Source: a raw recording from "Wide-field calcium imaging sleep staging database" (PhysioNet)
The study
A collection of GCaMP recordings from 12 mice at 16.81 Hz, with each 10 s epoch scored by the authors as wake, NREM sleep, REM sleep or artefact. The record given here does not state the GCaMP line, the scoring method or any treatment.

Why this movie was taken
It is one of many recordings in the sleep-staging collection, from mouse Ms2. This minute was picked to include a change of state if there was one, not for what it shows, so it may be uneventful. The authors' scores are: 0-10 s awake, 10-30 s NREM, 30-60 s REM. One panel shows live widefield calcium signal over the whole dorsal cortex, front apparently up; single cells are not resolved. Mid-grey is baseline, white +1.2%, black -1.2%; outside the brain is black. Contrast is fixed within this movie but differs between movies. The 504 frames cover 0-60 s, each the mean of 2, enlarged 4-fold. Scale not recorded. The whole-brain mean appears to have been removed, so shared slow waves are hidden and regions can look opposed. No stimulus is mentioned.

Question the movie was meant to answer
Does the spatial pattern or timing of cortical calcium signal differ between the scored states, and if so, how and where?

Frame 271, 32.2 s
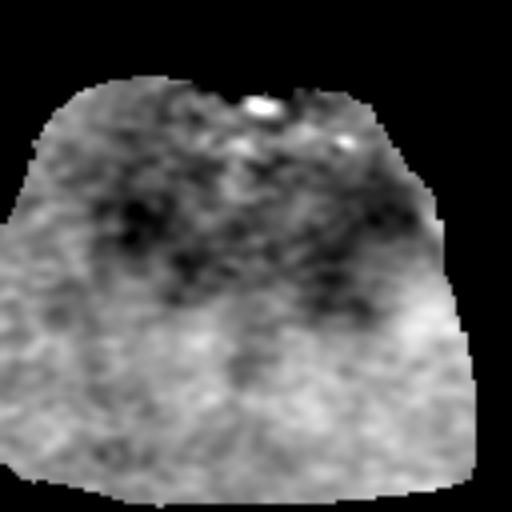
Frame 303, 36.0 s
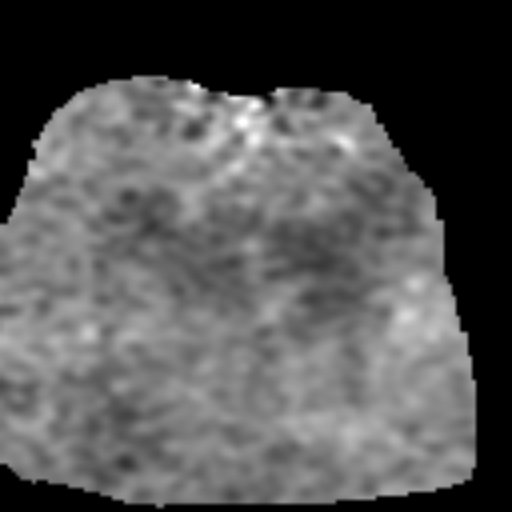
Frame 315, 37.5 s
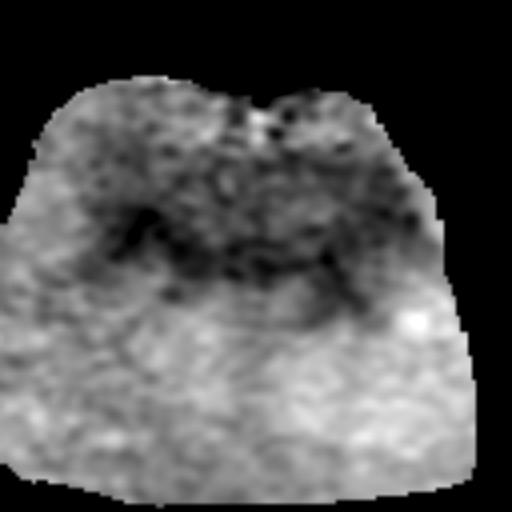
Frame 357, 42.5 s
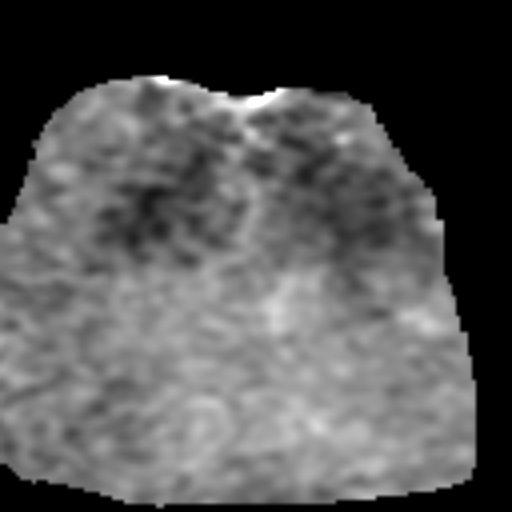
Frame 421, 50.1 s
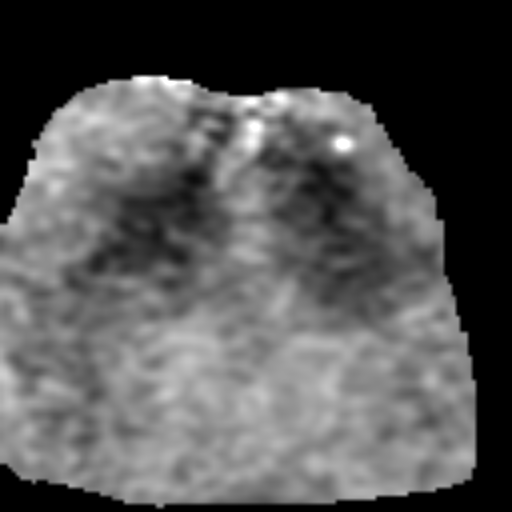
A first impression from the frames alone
The REM motor low loses its medial part over several seconds, well after the scored REM boundary. Seen: at 37.5 s the low is a band crossing the midline. By 42.7-50.1 s it is two lateral territories with medial cortex between them near or above baseline, while parietal and retrosplenial cortex rises. There was no step at 30 s. Inference: REM in this mouse may contain an early phase that keeps the NREM medial low and a later phase with a different layout, perhaps as cholinergic or thalamic drive reaches medial networks first. Known work reports motor suppression and retrosplenial activity in REM [PMC9653484]; the delayed medial release is the part worth following. Mean removal and the slow REM rise in blood volume [PMC7758068] are strong rivals.

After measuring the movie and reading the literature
Frontal low splits gradually around REM sleep onset
In one mouse, a dark band of low calcium signal across the front of the cortex split into two side patches over about 18 seconds around and after the scored start of REM sleep; the midline recovery was not clearly repeated in two other mice, and its cause is untested.

Two results limit this finding. Clear medial recovery beside the midline occurs in 1 of 3 NREM-to-REM movies. And late map change is not specific to REM: a movie of the same mouse without REM shows a late ramp of similar shape and larger size (RMS 0.34 against 0.22). The decisive tests, EEG theta and blood-volume correction, cannot be run here.

What is seen in Ms2 is nevertheless real in the pixels. The low crosses the midline in NREM and becomes two lateral patches in scored REM. Medial minus lateral signal, without the central 5 pixels, rises from about -0.15% to +0.45%. The two Ms2 movies without REM rose by at most 0.28 over 20 s, against 0.61 here, though Ms11 rose 0.60 during wake.

There is no late switch. The best ramp begins near 27.5 s and lasts 18 s. Lateral darkening comes first, with a half-time between 31 and 38 s depending on ROI; off-midline medial recovery follows at 41.7-45.5 s. That order held in all 300 ROI placements and in both hemispheres, but this is one bout. Recovery is posterior. Further forward, the bright middle is a narrow strip, probably the sagittal sinus, and tissue beside it falls further. The posterior strip also leads its flanks, so some vascular share is possible there too.

Ms4 and Ms6 also show posterior rise and lateral fall, at about 46-52 s with REM scored from 30 s. The direction is thus 3 of 3, but ROIs were chosen after viewing. Ms4's medial change is mainly on the midline; Ms6's is early and noisy; Ms11 in REM goes the other way.

I favour gradual REM entry at about 0.45. Mouse REM starts with 10-30 s in which cortex keeps slow waves or spindles (PMC13357931), and slow calcium power stays NREM-like for the first scored REM epoch in Ms2 and Ms4, but not Ms6. Blood volume is close behind at 0.35: its posterior rise leads the anterior by about 15 s (PMC13408869).

Subtracting one mean cannot produce the medial-lateral difference, but can produce apparent recovery, and pixelwise regression could do more. The minute was selected for a state change and averages two frames; neither makes a ramp this slow, but one excerpt cannot show how often it happens. The nearest paper, PMC9653484, already has the REM map and its gradual approach. Only the order, in one bout, is left as new. Medial-first drive is untested and not favoured by that order.

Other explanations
1. Blood volume, uncorrected or imperfectly corrected (about 0.35 as main cause). FOR: it begins to rise about 50 s before REM; at the change into REM the posterior, retrosplenial-first signal leads anterior by about 15 s (PMC13408869). A later lateral-anterior darkening would look like the lateral low. AGAINST: posterior-medial cortex is bright and brightens further, unless correction overshoots. Correction unknown; untested.
2. Sinus or vessel signal. FOR: anterior strip FWHM 10-13 px; Ms4 rise mainly on the midline (strip 0.05 to 0.31); in Ms2 the posterior strip leads its flanks (41.3 against 45.1 s). AGAINST for posterior Ms2: both flanks change, FWHM 31-47 px. Likely (0.7) for the anterior strip; about 0.2 as sole cause of the posterior part.
3. Removal of the mean. Subtracting one value cannot change medial minus lateral, but can make absolute recovery or lateral fall; pixelwise regression could alter the contrast too. Not excluded.
4. Ordinary drift between states or within wake. The size of map change is not unusual (fc11 RMS 0.34, main 0.22). The medial-lateral contrast is higher in the main movie (5 s maximum 0.52, against 0.27 and 0.05), but from only two control minutes.
5. Misplaced score boundary, up to one epoch. Not excluded in any movie; in Ms4 and Ms6 the 16-22 s delays exceed one epoch, but their specificity to REM is unproved.
6. First reader: separate early and late REM layouts with medial networks driven first. Drive is untested; the order seen is lateral change first, then medial, which does not favour it.

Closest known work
Nearest: PMC9653484 (opened): Thy1-GCaMP6s widefield with EEG/EMG. Same: motor cortex suppressed and retrosplenial raised in REM; medial against sensorimotor networks; REM-like map increases before REM; global signal regressed. Differs: large vessels masked; passages read do not describe the low splitting or medial recovery after lateral darkening. What is left as new is that order and split, in one bout of one mouse.
PMC13408869 (opened): blood volume. Same: slow regional sequence at NREM-to-REM, about 15 s. Differs: not calcium; posterior to anterior.
PMC13357931 (opened): electrodes. Same: 10-30 s early REM with NREM-like cortex. Differs: no cortical maps.
PMC7758068 (opened): large blood volume increases in both sleep states; no medial-lateral map in passages read.
PMC8143210 (abstract only): two-photon calcium in sleep; not a dorsal map.

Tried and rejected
Single step at 30 s: ramp fits better. Projection onto a late map as evidence of late REM reorganisation: withdrawn, since a movie without REM gives the same shape. Medial release in three mice: suggested by a check, not supported by off-midline ROIs. Simple mean subtraction as source of the contrast: rejected. Sinus as the whole explanation: not favoured for posterior Ms2, kept for the anterior strip and Ms4. Fast residual power to date the state change: inconclusive. A 26 s half-time for the anterior strip was not used: its 2.5 s SD (0.21) is nearly its change (-0.27 to 0.02). ROIs were placed by symmetry without an atlas, so area names are inferred.

